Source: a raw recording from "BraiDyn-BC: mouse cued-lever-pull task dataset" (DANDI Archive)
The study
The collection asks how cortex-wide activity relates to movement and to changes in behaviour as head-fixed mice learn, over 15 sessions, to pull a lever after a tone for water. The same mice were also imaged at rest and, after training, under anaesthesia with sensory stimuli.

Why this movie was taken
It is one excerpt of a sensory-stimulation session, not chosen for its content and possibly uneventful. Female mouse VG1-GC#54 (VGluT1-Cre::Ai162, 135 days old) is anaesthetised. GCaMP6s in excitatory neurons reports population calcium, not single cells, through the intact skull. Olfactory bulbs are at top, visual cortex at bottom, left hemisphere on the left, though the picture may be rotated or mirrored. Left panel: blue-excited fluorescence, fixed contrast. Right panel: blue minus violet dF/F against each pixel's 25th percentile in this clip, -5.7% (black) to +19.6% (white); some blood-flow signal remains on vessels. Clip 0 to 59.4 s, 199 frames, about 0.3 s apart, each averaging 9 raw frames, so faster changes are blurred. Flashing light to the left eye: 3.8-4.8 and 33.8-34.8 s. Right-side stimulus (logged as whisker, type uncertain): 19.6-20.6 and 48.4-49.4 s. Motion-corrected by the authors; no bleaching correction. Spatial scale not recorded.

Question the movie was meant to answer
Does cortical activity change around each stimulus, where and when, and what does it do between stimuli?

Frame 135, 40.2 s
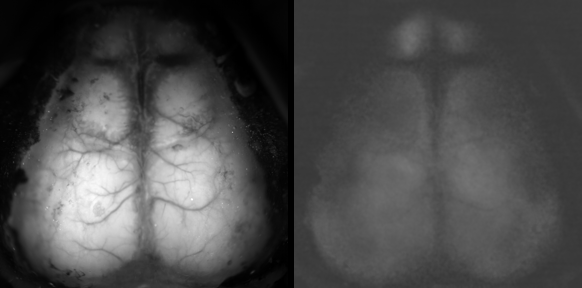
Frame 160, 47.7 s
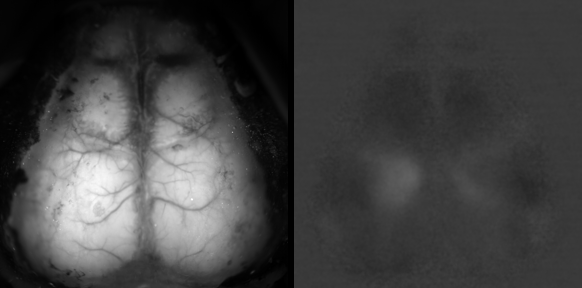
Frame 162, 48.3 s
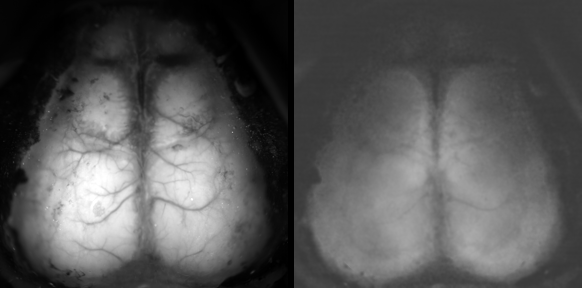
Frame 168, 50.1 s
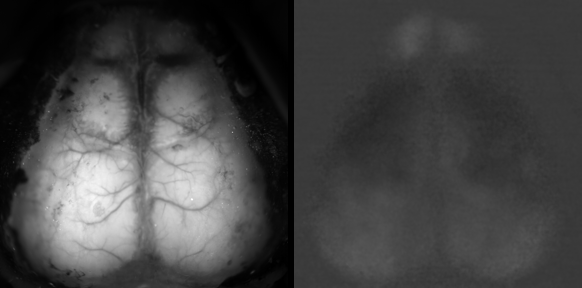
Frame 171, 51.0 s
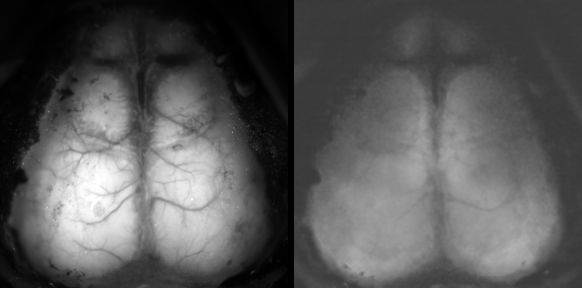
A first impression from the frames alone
A compact left module drops out of an Up state as a dim core inside an active ring, becomes the deepest silent spot, then is first to fire again. Seen: at 44.1 s the left patch has a dim core with a brighter rim while the surrounding cortex is active. At 45.6 s a round spot at nearly the same place is the lowest point of the cortex. At 47.7 s a larger focus covering that place is the brightest site. The notes describe the later hole and focus but not the ring. Inference: a small population skipped the Up state while activity passed around it, a local Down state with a definite border, and was therefore most recovered for the next one. A local increase in inhibition or a lapse of thalamic drive would look the same.

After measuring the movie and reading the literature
A cortical patch dims without skipping the wave
In one anaesthetised mouse, a small patch of probable touch cortex that looked like a dark hole in an active ring had in fact joined that wave, as it joined all 18 waves in the minute, and why it dimmed and later led a wave is untested.

Two tests came out against the first reading, and one could not be run. The patch did not skip the Up state: it rose more than the whole cortex in 18 of 18 waves and more than its surround in 17 of 18. A deficit does not reliably predict later leadership once gain is allowed for (rho -0.40, p 0.11, n=17). The decisive test, a predefined module over the 15-minute session at 30 Hz with violet separate, needs raw data not available here.

What is seen: at 44.1 s a small left medial patch, probably limb or trunk cortex, is slightly dimmer than a ring around it (3.25 against 3.85%). At 45.3-45.6 s it is the lowest point of the cortex, and at 47.7 s a focus covering 93% of the hole is the brightest cortical site. A whole Up state at 45.9-46.8 s, which the first reader left out, lies between hole and focus. In it the patch rose 9.47 against 7.99% but peaked about 1.2% below its surround. Just before the focus, the lowest point was in the other hemisphere.

Processing matters. Ring minus core at 44.1 s is -0.09, +0.29 or +0.66% depending on whether the 10th, 25th or 50th percentile is the baseline; the hole and focus keep their sign. The patch did fall faster than ring and surround in that frame step, which no additive baseline can cause. Blood-flow subtraction deepens the hole by about 0.5%, but blue alone still shows it. Averaging 9 frames hides leads shorter than 0.3 s, and the one-minute excerpt limits the count.

Best account: a module with large swings (top 1% of cortex in SD, falling more than its surround in 16 of 18 cycles) plus a slow local offset of unknown cause. Gain explains 49% of the core-surround difference and fails at the key frames: it predicts a brighter core at 44.1 and 46.5 s and a dimmer one at 47.7 s. Inhibition and thalamic drive are untested.

For recovery: raw peak deficit correlates with lead (rho -0.54, p 0.026; 0 of 282 blocks more negative). Against: trough deficit predicts neither lead nor first rise, at 7 deepest troughs the next rise ranged from the 5th to the 100th percentile, and two other mice gave -0.45 (p 0.07) and +0.18. The module was chosen after the event.

Dark-core rings recur in 2 of 2 other anaesthetised mice and 2 of 2 awake movies of this mouse, so they are not special to this sequence. Nearest opened paper, PMC7835516, reports focal onsets and local asynchrony under isoflurane. Only this particular sequence is new, and its parts are not shown to be linked.

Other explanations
1) Skipped Up state (first reader). Against: core rose more than the cortex in 18 of 18 waves. About 3%.
2) Local recovery (deficit makes the core lead the next wave). The needed test, full session at 30 Hz with a predefined module, cannot be run here. In this clip, against: gain-corrected rho -0.40 (p=0.11; 6% of 282 blocks more negative); trough deficit to first-frame excess rho -0.17 (p=0.50); trough deficit to lead rho -0.15 (p=0.57); peak deficit to lead over the annulus rho -0.40 (p=0.11); deficit to next relative amplitude rho -0.05 (p=0.84); right module raw rho -0.34 to -0.37 (p 0.15-0.18); other mice, left -0.45 (p=0.07) and +0.18 (p=0.57), right -0.21 and -0.07. At 7 troughs with the core lowest, rise percentiles were 0.46, 0.05, 0.97, 0.82, 0.26, 0.67, 1.00. For: raw rho -0.54 (p=0.026, n=17, uncorrected for the variants tried; 0 of 282 blocks more negative; leave-one-out -0.63 to -0.44); gain-corrected deficit to lead against first definition -0.50 not used because it is a raw mean (p=0.04); right residual to first-frame excess -0.49 (p=0.046). About 13%.
3) Baseline choice. Can make or erase the ring at 44.1 s, not the hole or focus. About 50% as the main reason the core looks dimmer than its ring in that frame.
4) Blood-flow correction. Violet inferred from 8-bit panels differs by 0.1% at 44.1 s and about 0.5% at 45.6-47.1 s; blue alone still shows a hole (-2.15 against -2.62 corrected at 45.6 s; -0.70 against -1.15 at 46.5 s). Contributes, not sole cause; violet frames were not available.
5) Inhibition or a lapse of thalamic drive: not testable.

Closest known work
Nearest opened: PMC7835516 (passages): wide-field calcium imaging under isoflurane in rats; bursts start at a spatially shifting focus, some later waves stay local, homotopic areas mirror. Same: focal onsets, local asynchrony, bilateral pairing. Differs: species, drug, faster imaging; passages read show no dim core within a ring and no deficit-to-lead test. Left as new: only this one ring-hole-focus sequence, with an unproven link between its parts.
PMC5401891 (passages): mouse voltage imaging, barbiturate; some pixels terminate while others are recruited, local and global waves form a continuum. Same: staggered termination. Differs: no single-module history test seen.
PMC10011502 (passages): mouse wide-field GCaMP6f, ketamine/xylazine; several propagation modes, spatially varying local parameters. Differs: modelling, no ring seen.
PMC4686423 (abstract only): thalamic reticular activation causes restricted slow waves. PMC8790481 (abstract only): local adaptation model.

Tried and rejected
Skipped Up state: rejected, 18 of 18 rises exceed cortex. Gain, or gain plus rate, as the cause of ring and focus: rejected; my first draft said large swings would produce them, which was wrong for 44.1 s. Trough depth as predictor of lead or first rise: none. Deficit as predictor of next relative amplitude: none. Frozen frames: none, smallest change 0.9 grey levels. Clipping: core clips at 12.6-15.0, 18.0, 22.8, 26.4 and 55.5 s and near 32 s, not at 42.6-48.3 s. Half-depth area of the 44.1 s core could not be defined. The closed-ring count (0.5% in every quadrant) did not flag 44.1 s; it first flagged 44.4 s (9 episodes, 23 frames on the left; more than any of 209 grid positions, maximum 20).

